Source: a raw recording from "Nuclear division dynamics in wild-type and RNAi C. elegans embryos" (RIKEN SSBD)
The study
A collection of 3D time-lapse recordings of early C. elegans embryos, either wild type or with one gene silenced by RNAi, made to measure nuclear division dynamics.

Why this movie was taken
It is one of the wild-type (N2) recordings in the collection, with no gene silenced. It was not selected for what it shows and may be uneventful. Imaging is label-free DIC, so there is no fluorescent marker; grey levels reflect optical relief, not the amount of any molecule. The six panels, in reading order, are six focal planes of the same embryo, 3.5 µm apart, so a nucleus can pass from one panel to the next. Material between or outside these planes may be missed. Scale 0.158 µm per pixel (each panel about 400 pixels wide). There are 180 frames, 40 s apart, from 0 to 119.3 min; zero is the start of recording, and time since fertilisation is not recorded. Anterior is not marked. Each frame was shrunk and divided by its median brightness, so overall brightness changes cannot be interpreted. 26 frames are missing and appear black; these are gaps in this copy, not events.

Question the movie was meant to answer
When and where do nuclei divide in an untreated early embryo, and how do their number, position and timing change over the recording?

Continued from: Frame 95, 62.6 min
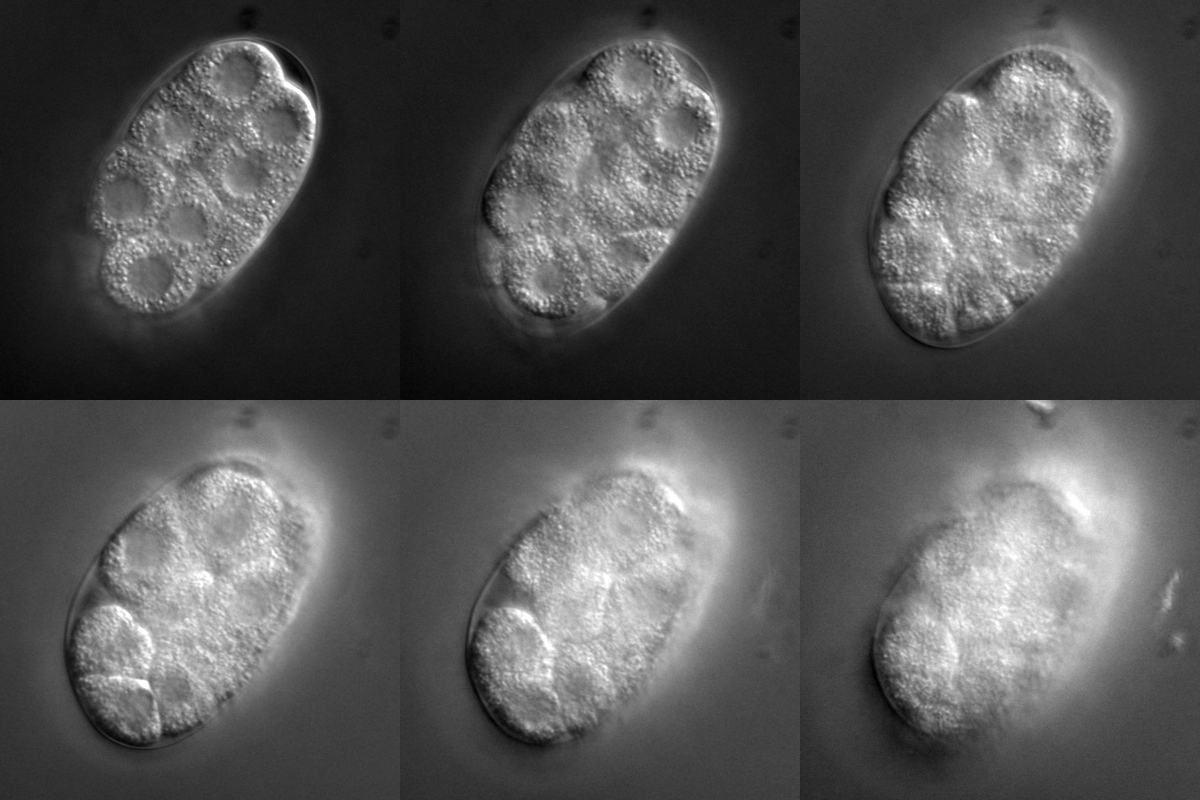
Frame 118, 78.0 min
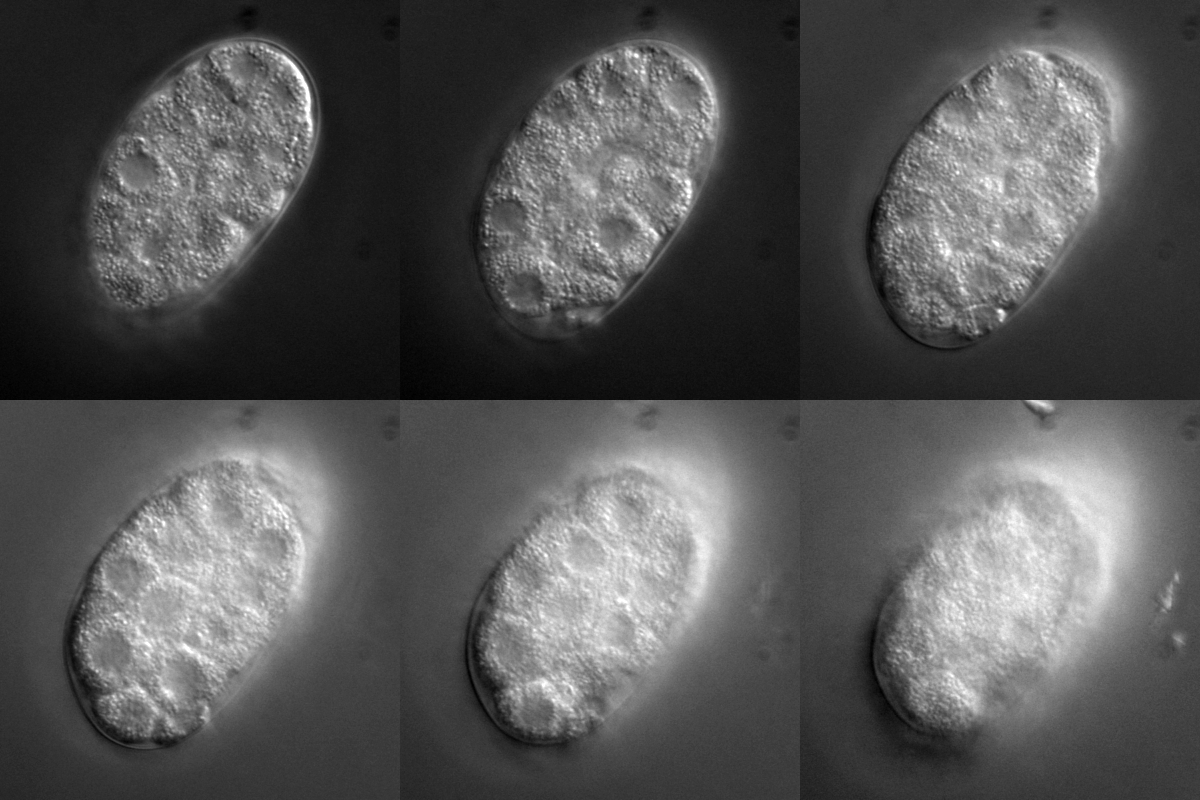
The AB lineage passes through another division and returns to interphase, bringing the embryo to roughly 24 cells. AB nuclei near the surface are softening at 65.3 min, and several have broken down by 66.7 min, when new clefts split cells at the anterior end and on the posterior-dorsal surface. Small nuclei reform from about 68 min and later enlarge. That puts the AB cycle near 17 min, still lengthening, though individual divisions cannot all be traced.

Both probable C daughters have nuclei by 64.0–65.3 min, one dorsal beside P3 and one deep near the embryo's middle; the dorsal cell spreads and closes its gap. Between 66.7 and 69.3 min a cleft opens across P3's territory. It leaves a rounded cell at the posterior pole (probably D) and a smaller granular one ventral to it beside Ep (probably P4), about 25 min after P2's furrow.

MSp's nucleus blurs from about 74 min. Both it and MSa's have lost their outlines by 76.7 min, as clefts cut the ventral surface, about 21 min after MS furrowed. Ea and Ep keep their nuclei; in other work P2 signaling makes E express more WEE-1.1, which prolongs their cycle to about 42 min, against 22–24 min for MSa and MSp [PMC4152275].

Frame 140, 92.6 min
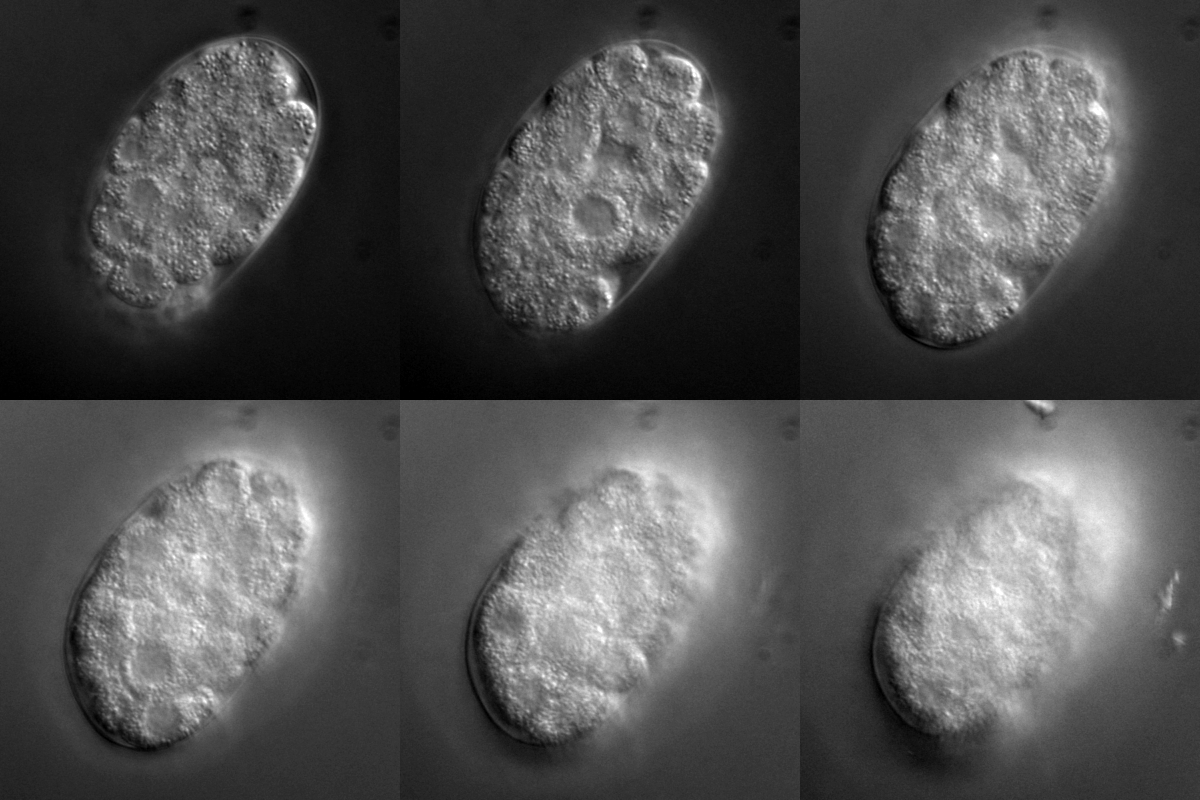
C's daughters divide first, then the AB lineage enters another round after its longest interphase so far, while both probable E cells stay out of mitosis. The two deep nuclei read as C's daughters fade between about 81 and 84 min, some 22 min after C furrowed, consistent with envelope breakdown, although their furrows are not traced.

Large AB nuclei persist in the anterior half through 85.3 min. At 90.0 min a rounded cell bulges at the anterior end while other nuclei remain intact, and by 92.0–92.6 min clefts separate many small rounded cells there. The interval since AB's last furrowing is about 24–25 min, up from 17, with some loss of synchrony. Two crisp posterior-dorsal nuclei in the second plane disappear in this round, one by 89.3 and one by 92.0 min; they reformed with the AB set near 70 min, so they are probably AB descendants. Completion should leave more than 40 cells, but not all can be counted.

Ea's probable nucleus shifts 3–4 µm away from the ventral surface, and another nucleus, perhaps an MS descendant's, lies ventral to it from about 79 min. Ep's persists deeper and more posterior. A gap opens posterior-ventrally by 90.0 min. These changes fit early gastrulation, linked in other work to apical contractile flows [PMC3583717], but identity and ingression remain unproven.

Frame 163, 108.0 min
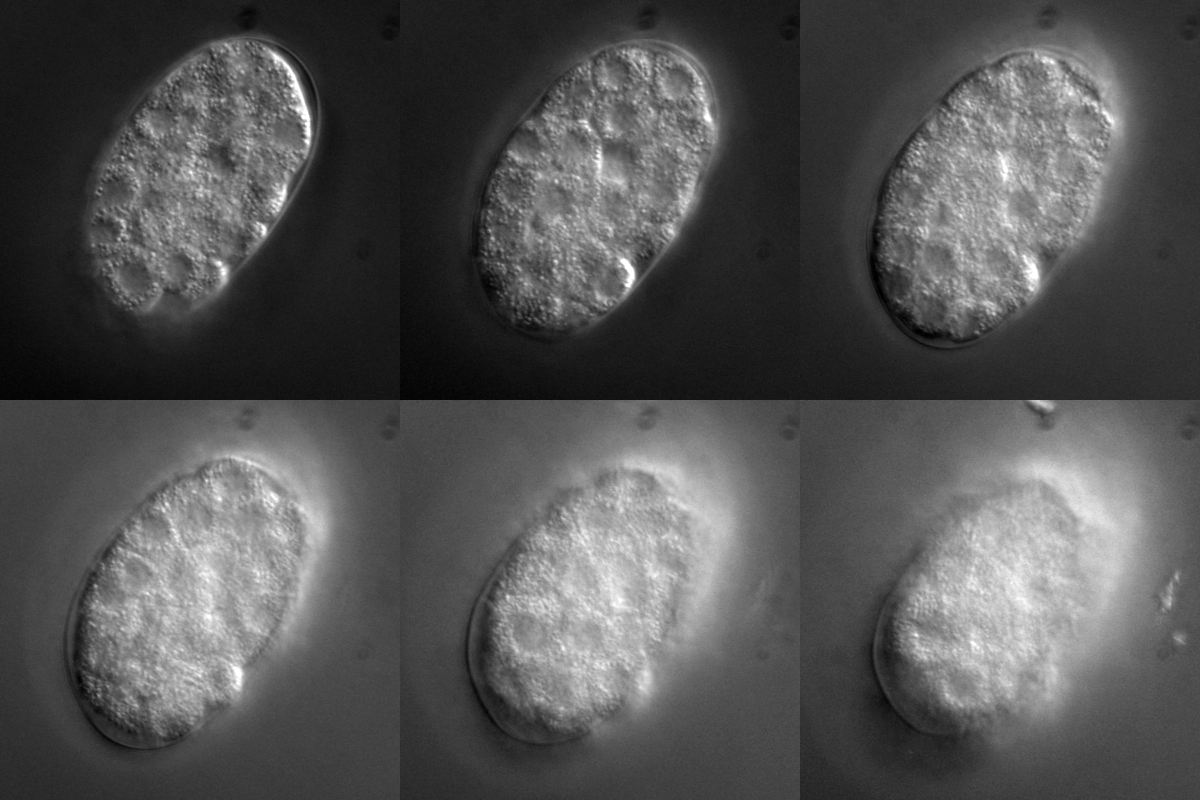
The AB descendants finish their division round and settle into another long interphase, while the E cells and a few other posterior cells divide on their own schedules. The clefts around the anterior cells flatten by 95.3 min, mostly within 3 min of furrowing, and nuclei enlarge into several sharp discs in the second plane by 102.6–108.0 min. No AB mitotic round is evident about 15 min after the last furrows.

Ea's probable nucleus softens at 95.3 min and loses its outline between 96.0 and 96.7 min; a deeper, more posterior one, probably Ep's, fades between 98.7 and 100.0 min. Two nuclei fading in turn in different planes favors mitosis over movement in depth, although furrows are not resolved. Both events come about 40 min after E furrowed and Ea's about 20 min after MSa and MSp broke down, matching the roughly 42-min E-daughter cycle and 19-min lag behind MS in wild type [PMC4152275].

At 102.6 min a rounded posterior cell bulges beside a cleft, possibly D or a C descendant dividing, and relaxes by 108.0 min. A rounded cell, probably P4, keeps its ventral position and a clear nucleus. The gap in front of it deepens through 100.0 min, then narrows as neighbours probably spread over it, fitting gastrulation without proving ingression.

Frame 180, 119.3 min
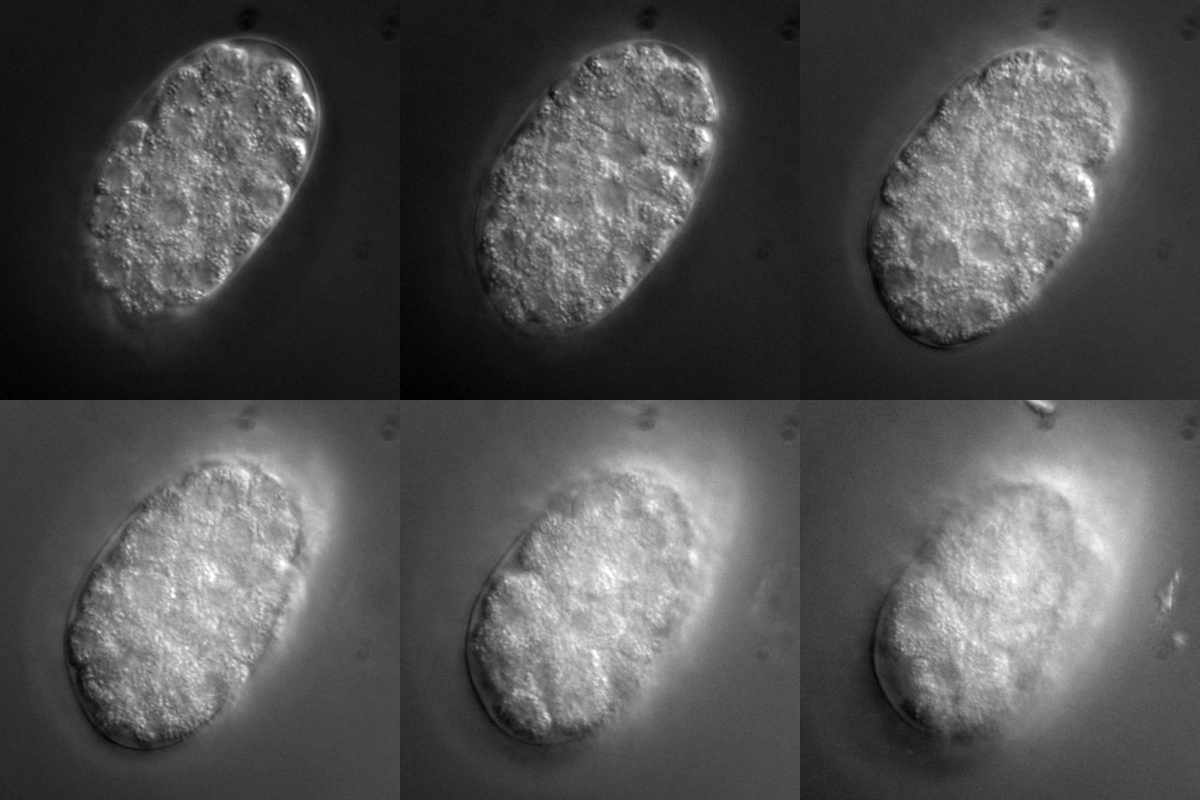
The AB descendants begin another division round as the recording ends. Several large anterior nuclei, still sharp at 108.0 min, are no longer distinct in the second plane by 119.3 min. Small rounded cells separated by clefts scallop the anterior and ventral surface in the first three planes, mostly appearing after 117.3 min, which fits mitotic cortical tension and furrowing. That makes this AB interval about 27 min, close to the last one. A few nuclei persist, so synchrony is incomplete, and these divisions are not seen to finish.

The posterior-ventral gap beside the probable P4 narrows after 110.0 min and is closed by 119.3 min, leaving a smooth outline where that cell's rounded edge had been exposed. Neighbours have probably spread over it; in other work P4 internalizes during gastrulation, but its final position is not traceable.

A large posterior nucleus in the first plane disappears by about 113 min, and a dorsal notch is deep in the fifth plane by 117.3 min. C descendants may be dividing, though movement in depth could contribute.

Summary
The embryo divides a fixed cytoplasmic volume into lineages with different cycle lengths. The pseudocleavage furrow relaxes and the pronuclei meet by 0.7 min. They then center, and the spindle forms along the long axis. Cleavage near 8 min gives a larger AB and a smaller P1. In other work, PAR polarity creates this inequality, and cell size and unequally inherited regulators set the cycle lengths.

AB's spindle and its boundary with P1 swing together from 20 min, from transverse to about 45° oblique. AB cleaves at 21.3 min and P1 at about 23.3 min. ABa and ABp divide together at 34.7 min, EMS at 38.7 min and P2, unequally, at 42.7 min. The AB granddaughters follow at 49.3 min, then MS, E and C between 56 and 62 min. P3 probably cleaves near 68 min, MSa and MSp near 77 min and C's daughters after about 83 min. Ea and Ep lose their nuclei only at 96–100 min. Nuclei lose their outlines before each traced furrow, reform small near the new boundaries, then often move inward. Cells round up to divide, then spread over their neighbours.

Later AB rounds furrow near 66–67, 90–92 and 117–119 min, with looser synchrony. The movie ends during the last one.

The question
The movie answers it partly: clearly to about eight cells, well to about fifteen, and only in outline afterward. Nuclei divide throughout the embryo, with AB leading at the anterior and dorsal sides and the posterior lineages following. Cell number goes from one to two (8–10 min), four (23.3), six (34.7), seven (38.7), eight (42.7), probably twelve (49.3–52.7), then about fifteen (62.6). Roughly 24 by 70 min and over 40 after 92.6 min are expected totals, not counts. AB intervals are about 13, 13, 15, 17, 24–25 and 27 min. MS's daughters take about 21 min, C's about 22 and E's about 40. The frames at 23.3, 38.7 and 56.7 min show the lineage order best. Later nuclei overlap in depth, identities of late cells are inferred from position and timing, and planes and frames are missing.

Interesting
1. The AB cycle lengthens gradually, then jumps from about 17 to 24–25 min and stays near 27 min. In other work, cycle length rises as a power of falling cell volume in AB and MS, more steeply in C and P, and hardly at all in E and D [PMC4309120]. A jump could also mean slower replication or a checkpoint change. Confidence is moderate, because later rounds are judged from clusters of cells. Histone and PCNA reporters with lineage tracing would time S phase, and *chk-1* RNAi or altered embryo size would test the causes.

2. The first two furrows close off-center, and AB's advances mainly from the side opposite P1 (21.3 min). Anillin is known to make the zygote's ring unilateral [PMC12013513]; in AB, contact with P1 might restrain ingression there. Confidence is good for the asymmetry, low for the cause. NMY-2 and membrane reporters in intact and separated AB cells, with anillin or septin RNAi, would test it.

3. A posterior-ventral gap opens by 90 min beside a probable P4 and closes by 119.3 min, after Ea's probable nucleus has moved 3–4 µm inward. Neighbours may be spreading over internalizing cells, as in the converging extensions described elsewhere [PMC3583717]. Confidence is good for closure, low for identity. PGL-1 and END-1 reporters with membrane imaging would identify the cells and track their depth.

